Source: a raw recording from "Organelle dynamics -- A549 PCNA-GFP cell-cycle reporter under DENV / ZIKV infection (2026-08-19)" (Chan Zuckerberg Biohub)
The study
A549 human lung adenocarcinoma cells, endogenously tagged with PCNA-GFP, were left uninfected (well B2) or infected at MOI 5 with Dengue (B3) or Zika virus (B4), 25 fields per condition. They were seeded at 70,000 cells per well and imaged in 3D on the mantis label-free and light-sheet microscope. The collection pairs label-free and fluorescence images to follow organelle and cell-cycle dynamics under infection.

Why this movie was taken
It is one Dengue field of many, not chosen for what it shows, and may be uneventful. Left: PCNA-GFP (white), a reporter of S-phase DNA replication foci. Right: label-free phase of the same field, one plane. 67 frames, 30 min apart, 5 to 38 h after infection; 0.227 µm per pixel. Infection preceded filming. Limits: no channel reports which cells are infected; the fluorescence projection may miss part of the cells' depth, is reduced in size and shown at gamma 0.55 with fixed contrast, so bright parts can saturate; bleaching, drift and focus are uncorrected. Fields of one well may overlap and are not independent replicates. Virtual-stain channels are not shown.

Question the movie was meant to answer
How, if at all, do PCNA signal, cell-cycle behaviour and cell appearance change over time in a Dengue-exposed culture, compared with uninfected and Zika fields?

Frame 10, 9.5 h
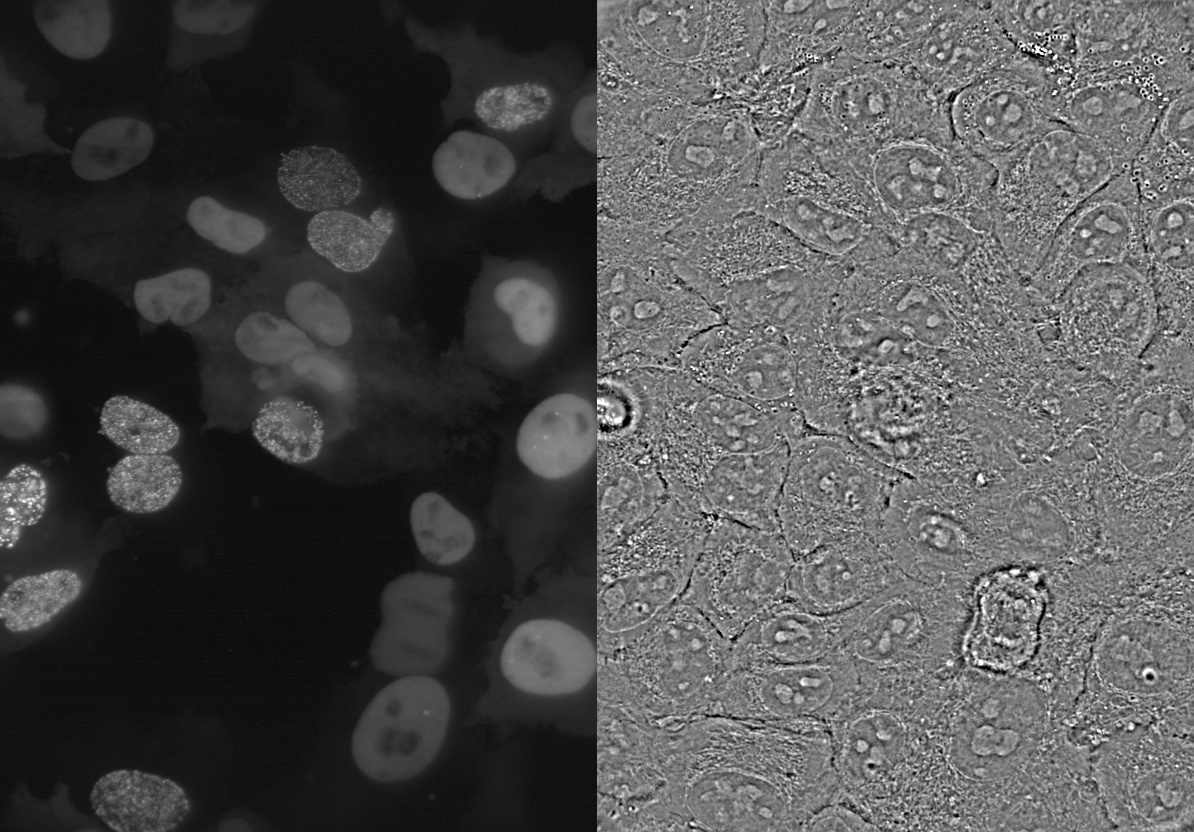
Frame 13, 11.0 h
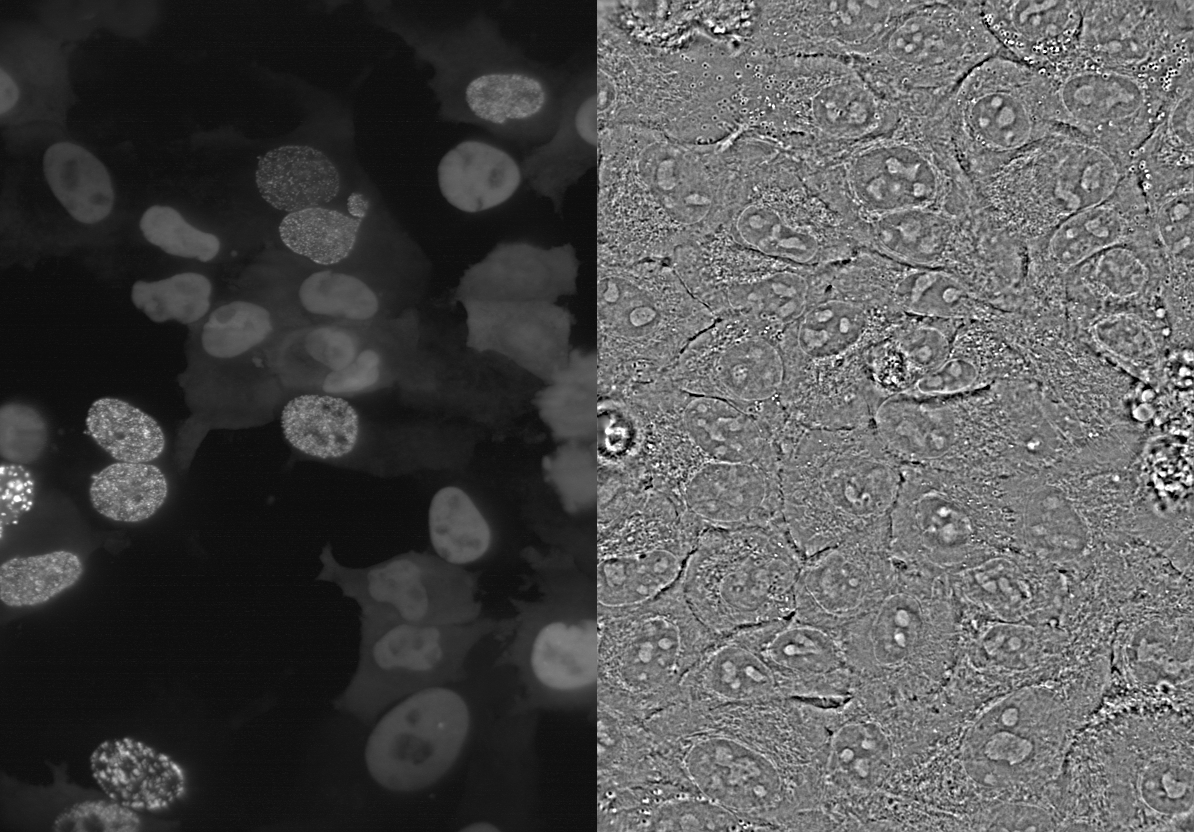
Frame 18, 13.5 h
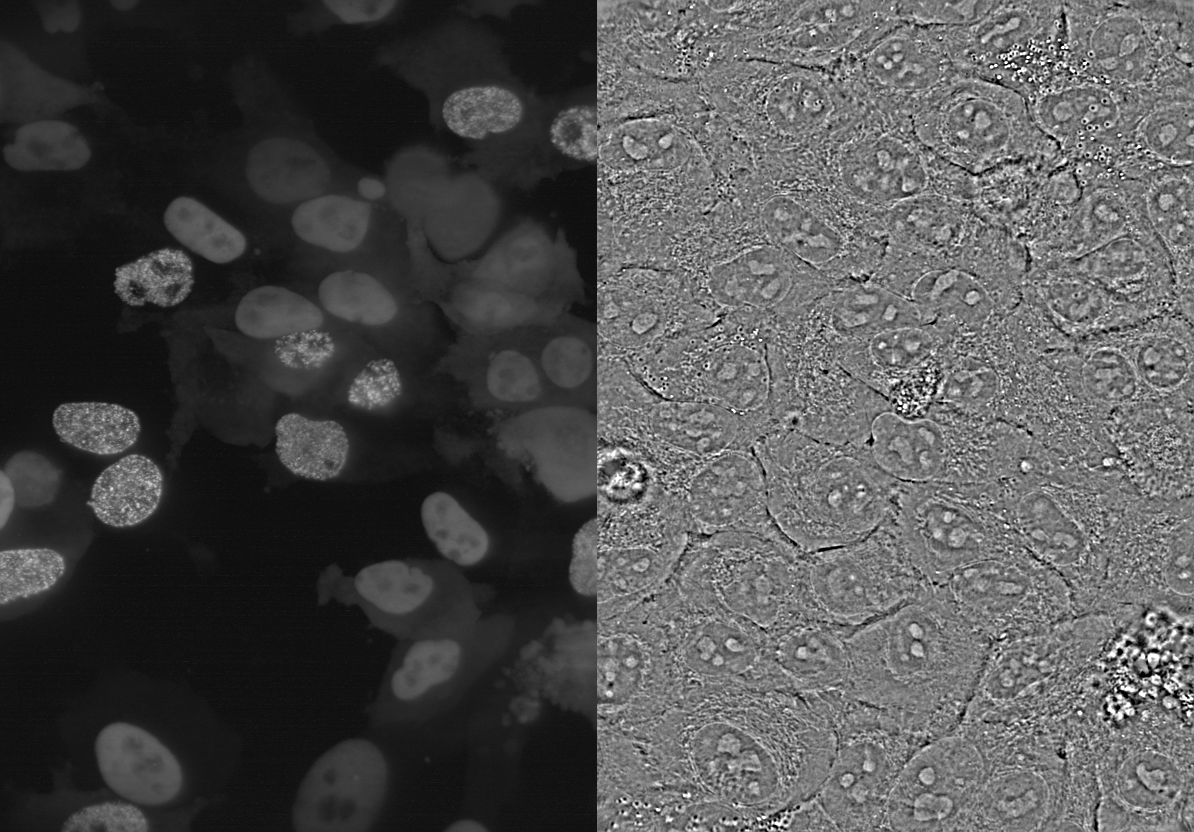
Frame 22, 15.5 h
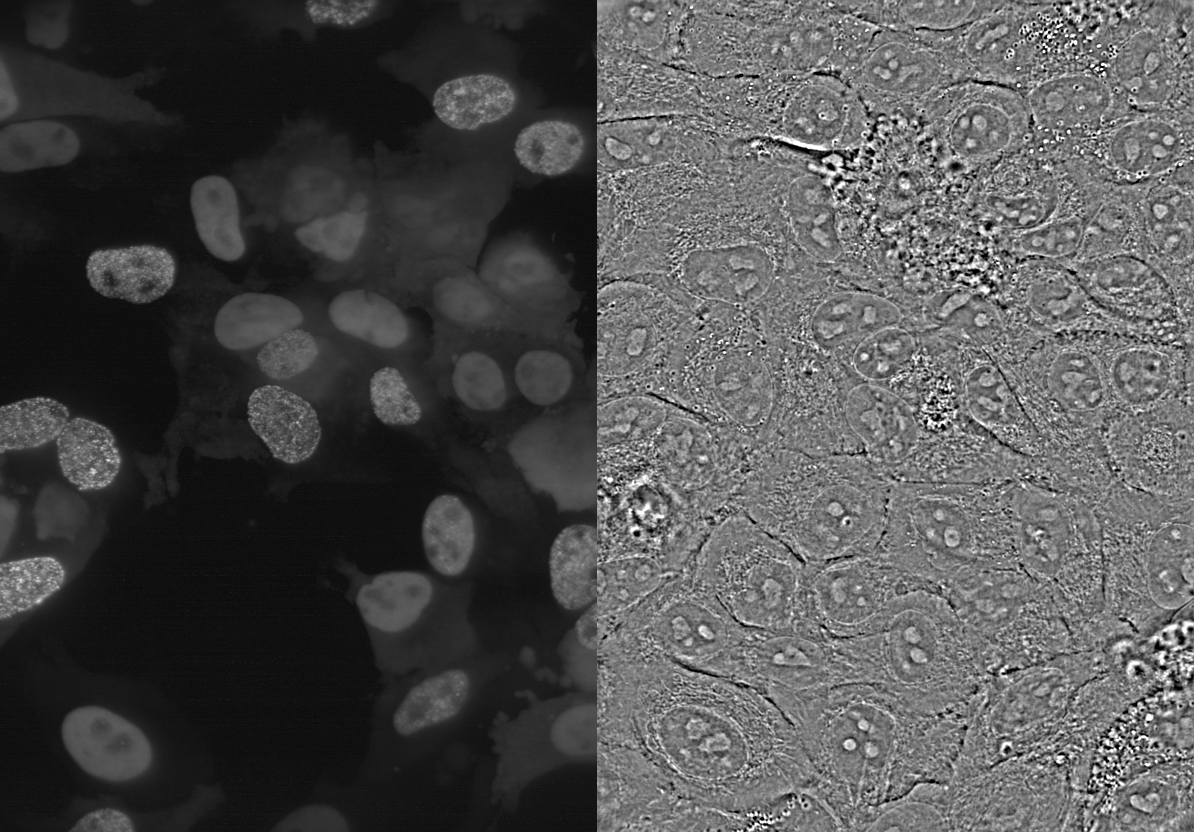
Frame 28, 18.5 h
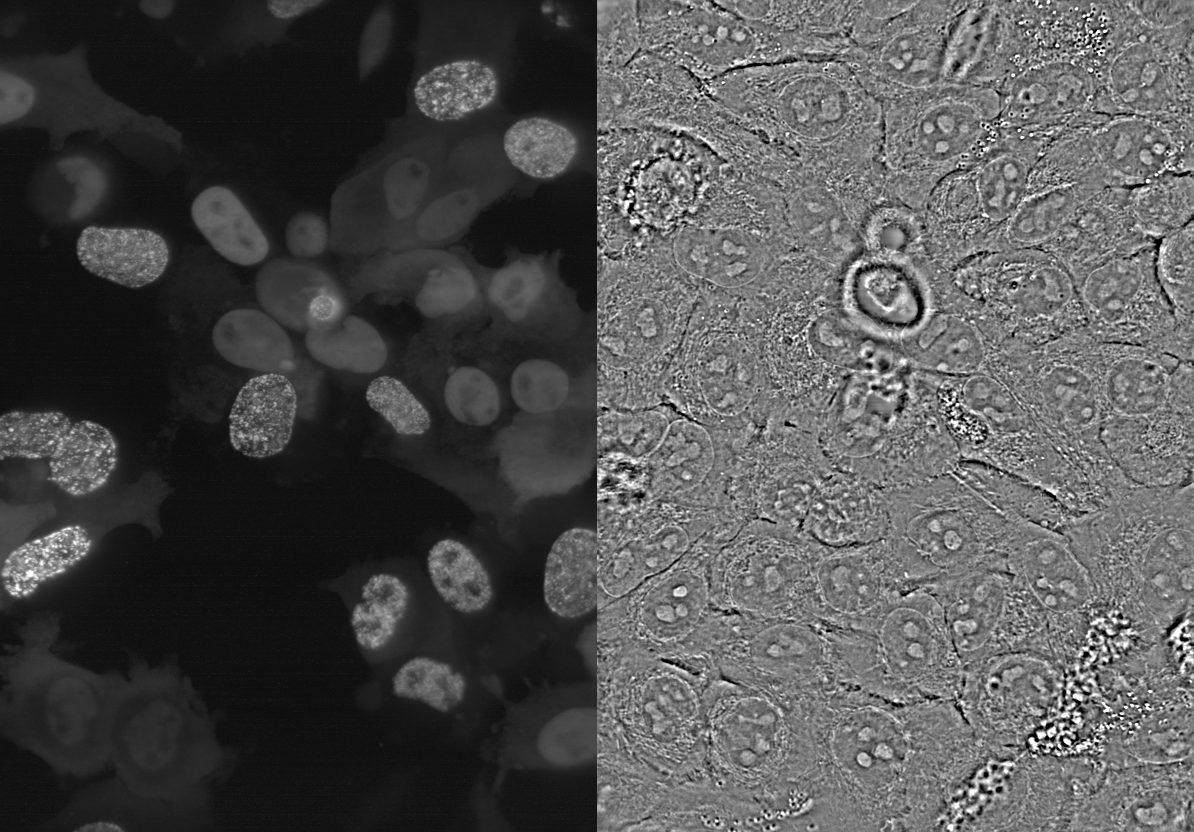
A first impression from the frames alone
Two of about four tagged survivors are probably sisters born during the movie, so fate may run in lineages. The notes treat the 9.5 h division and the late lower-right pair separately. Following the contact-sheet frames, the two G1 daughters keep their order and position through 10.5, 12.5, 13.5, 15.5 and 18.0 h and become the pair still intact at 38.0 h. One gains foci by about 15.5 h and the other by about 17.5 h (roughly 6 and 8 h after anaphase), and both then outlive almost every tagged neighbour. A third S-phase nucleus beside them dies at 21.0 h, so a protected neighbourhood alone does not explain their survival. The 17.0 h lower-left daughters show the opposite shared outcome, probably both dying at 22.0 to 23.0 h. Shared survival and shared death in sisters would suggest an inherited state, such as infection status at division, interferon response or apoptotic protein levels. In other systems sisters share death timing through inherited protein levels. With so few pairs this is a hypothesis.

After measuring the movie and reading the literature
Surviving sister pair real; lineage rule unproven
In a dengue-exposed culture two late survivors really are sisters born during filming, but only 2 of 10 traced sister pairs survived together and 3 of 10 split, including one pair in the same movie, so a shared mother does not settle who lives.

Two tests the lineage idea needs are lacking or negative. Sharing the live-or-die outcome is not above chance (7 of 10 pairs, 5.2 expected, p 0.29), and a proper comparison with equally close unrelated cells was not run. Infection and interferon cannot be seen at all.

The tracing itself is right. A cell in the lower right divides at 9.5 h, its two daughters stay in view in every frame, and they are the touching pair still intact at 38 h. They start replicating DNA 6 and about 7.5-8 h after anaphase. A neighbour dies at 21 h, though its replication foci had already faded by 19.5 h. The lower-left daughters born near 17 h die within about an hour of each other, at 22 and 23 h.

The same movie holds a counterexample. Another late survivor was born at the 10 h mitosis right of centre. It and its sister begin replication in the same frame, yet the sister dies at 29.5 h while it is intact at 38 h. In another Dengue field one sister dies at 25.5 h and the other lasts to the end.

Of ten sister pairs scored by hand in four Dengue fields, two survived together, five died and three split. Their death times, capped at the end of filming, differ by 3.8 h on average, against 8.0 h when partners are reshuffled with birth times respected (p 0.009; 0.018 without the claimed pair). So these sisters may share a clock more than a verdict. But scoring was unblinded, the fields share one well and may overlap, and sisters share a neighbourhood. In three of four neighbour trios a sister was at least as close to an unrelated cell as to its own sister.

Such partial likeness is known. Sister death times correlate in cisplatin-treated cancer cells with distance controlled (PMC6299096), A549 sisters under a toxin tend to die in the same way (PMC6039982), and heritable interferon states with many split sisters are described (PMC9910831). Only the dengue-exposed setting would be new.

The projection is unlikely to have made the main pair, since phase shows the same division, but it could shift or hide deaths in crowded pairs.

One side lead, in one cell: the upper sister loses most foci at 29 h, stays nearly diffuse for about 4 h, then rebuilds them. Its touching sister stays sharp, and three uninfected nuclei show no such gap.

The decisive test is available to the owners: the archive's lineage graph over all 25 Dengue fields, with neighbours matched for distance and cell-cycle phase.

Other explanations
1. Chance joint survival of two cells: about 0.35. For: outcome no more shared than chance (p 0.29); another late survivor's sister dies. Against: the timing statistic.
2. Shared local conditions (virus dose, neighbours, interferon, crowding) rather than inheritance: about 0.25, and it may combine with inheritance. For: sisters stay adjacent; the reshuffle does not match distance. Against: the adjacent third nucleus dies at 21 h, an isolated case.
3. Mistaken tracking: below 0.03 for the claimed pair (every frame, no crossing); higher for some of the other nine.
4. Survival because they were in S phase: not excluded as a contribution. Against as a full account: the split pair entered S together at f32 and one died at f50.
5. Inherited infection status or interferon state: untestable here.
6. Imaging artefact: the projection may miss depth and overlap nuclei, which could hide a death or blur which of two stacked nuclei is which. It is unlikely to create the claimed pair, which lies flat and separate at division with phase agreement. It could shift other death frames by one or two. For the foci gap, whole-nucleus defocus is unlikely because the touching sister stays sharp in the same frames, but a depth effect is not excluded.

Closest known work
Nearest: PMC6299096 (opened, passages): colon cancer cells under cisplatin; sister times to death correlate at about 0.64 in 93 pairs, cousins at about 0.38; unrelated cells at similar distances are less alike. Same: sister death concordance. Differs: drug, not virus; far larger, with the distance control that I lack. Left as new: only the dengue-exposed setting, in 10 pairs.
PMC6039982 (opened, passages): A549, the same cell line, with a toxin; sisters tend to die by the same mode. Differs: toxin; the passages read concern death mode more than time.
PMC9910831 (opened, passages): transiently heritable interferon responder fate in mouse fibroblasts; in 77% of the cases it estimates, only one sister responds. A candidate mechanism, with many split sisters. Differs: no death, no dengue.
PMC4461398 and PMC12469175 (abstracts only): fractional killing by TRAIL; inheritable drug-persister states.
PMC9640912 (abstract only): single-cell live dengue reporter; the abstract mentions no lineage. No paper on sister fate in dengue or Zika infection was found.

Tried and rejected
Shared outcome as a rule: rejected as universal (3 of 10 split; clear cases 50/67+ in main, a check+ in 0014).
Neighbour trios (4, hand picked): neighbours differ by 9.2 h on average against 6.1 h for the same sisters, but one by one this is weak. In 0014 the surviving sister matches its unrelated neighbour (both alive) and not its sister (12.5 h apart). In main the sister dying at f50 is nearer a neighbour dying at f42 (4 h) than its sister (at least 8.5 h). In 0041 one sister is 3.5 h from both.
Subset tests: pairs born before f20, n 6, timing p 0.015 and outcome p 0.15; without late-born or near-tie pairs, n 8, timing p 0.024 and outcome p 0.22.
Pairs left out: 0085 pair born f5, whose upper nucleus loses foci and compacts at about f52 while its sister stays in S at f67 (death unclear); counted as a split it would make 7 of 11 alike and 4 of 11 split, and raise the mean gap to about 4.1 h. The two round nuclei at the right of main (division unresolved, possibly binucleate, failing about together near f42-43) and the touching left pair (division before filming) would favour concordance. 0014 pair born f12: one dead at f28-29, the other hidden later.
Flavivirus report of PCNA foci loss or S-phase pause: none in the titles and openings returned.
Uninfected field 0084 was too sparse for a pair comparison.

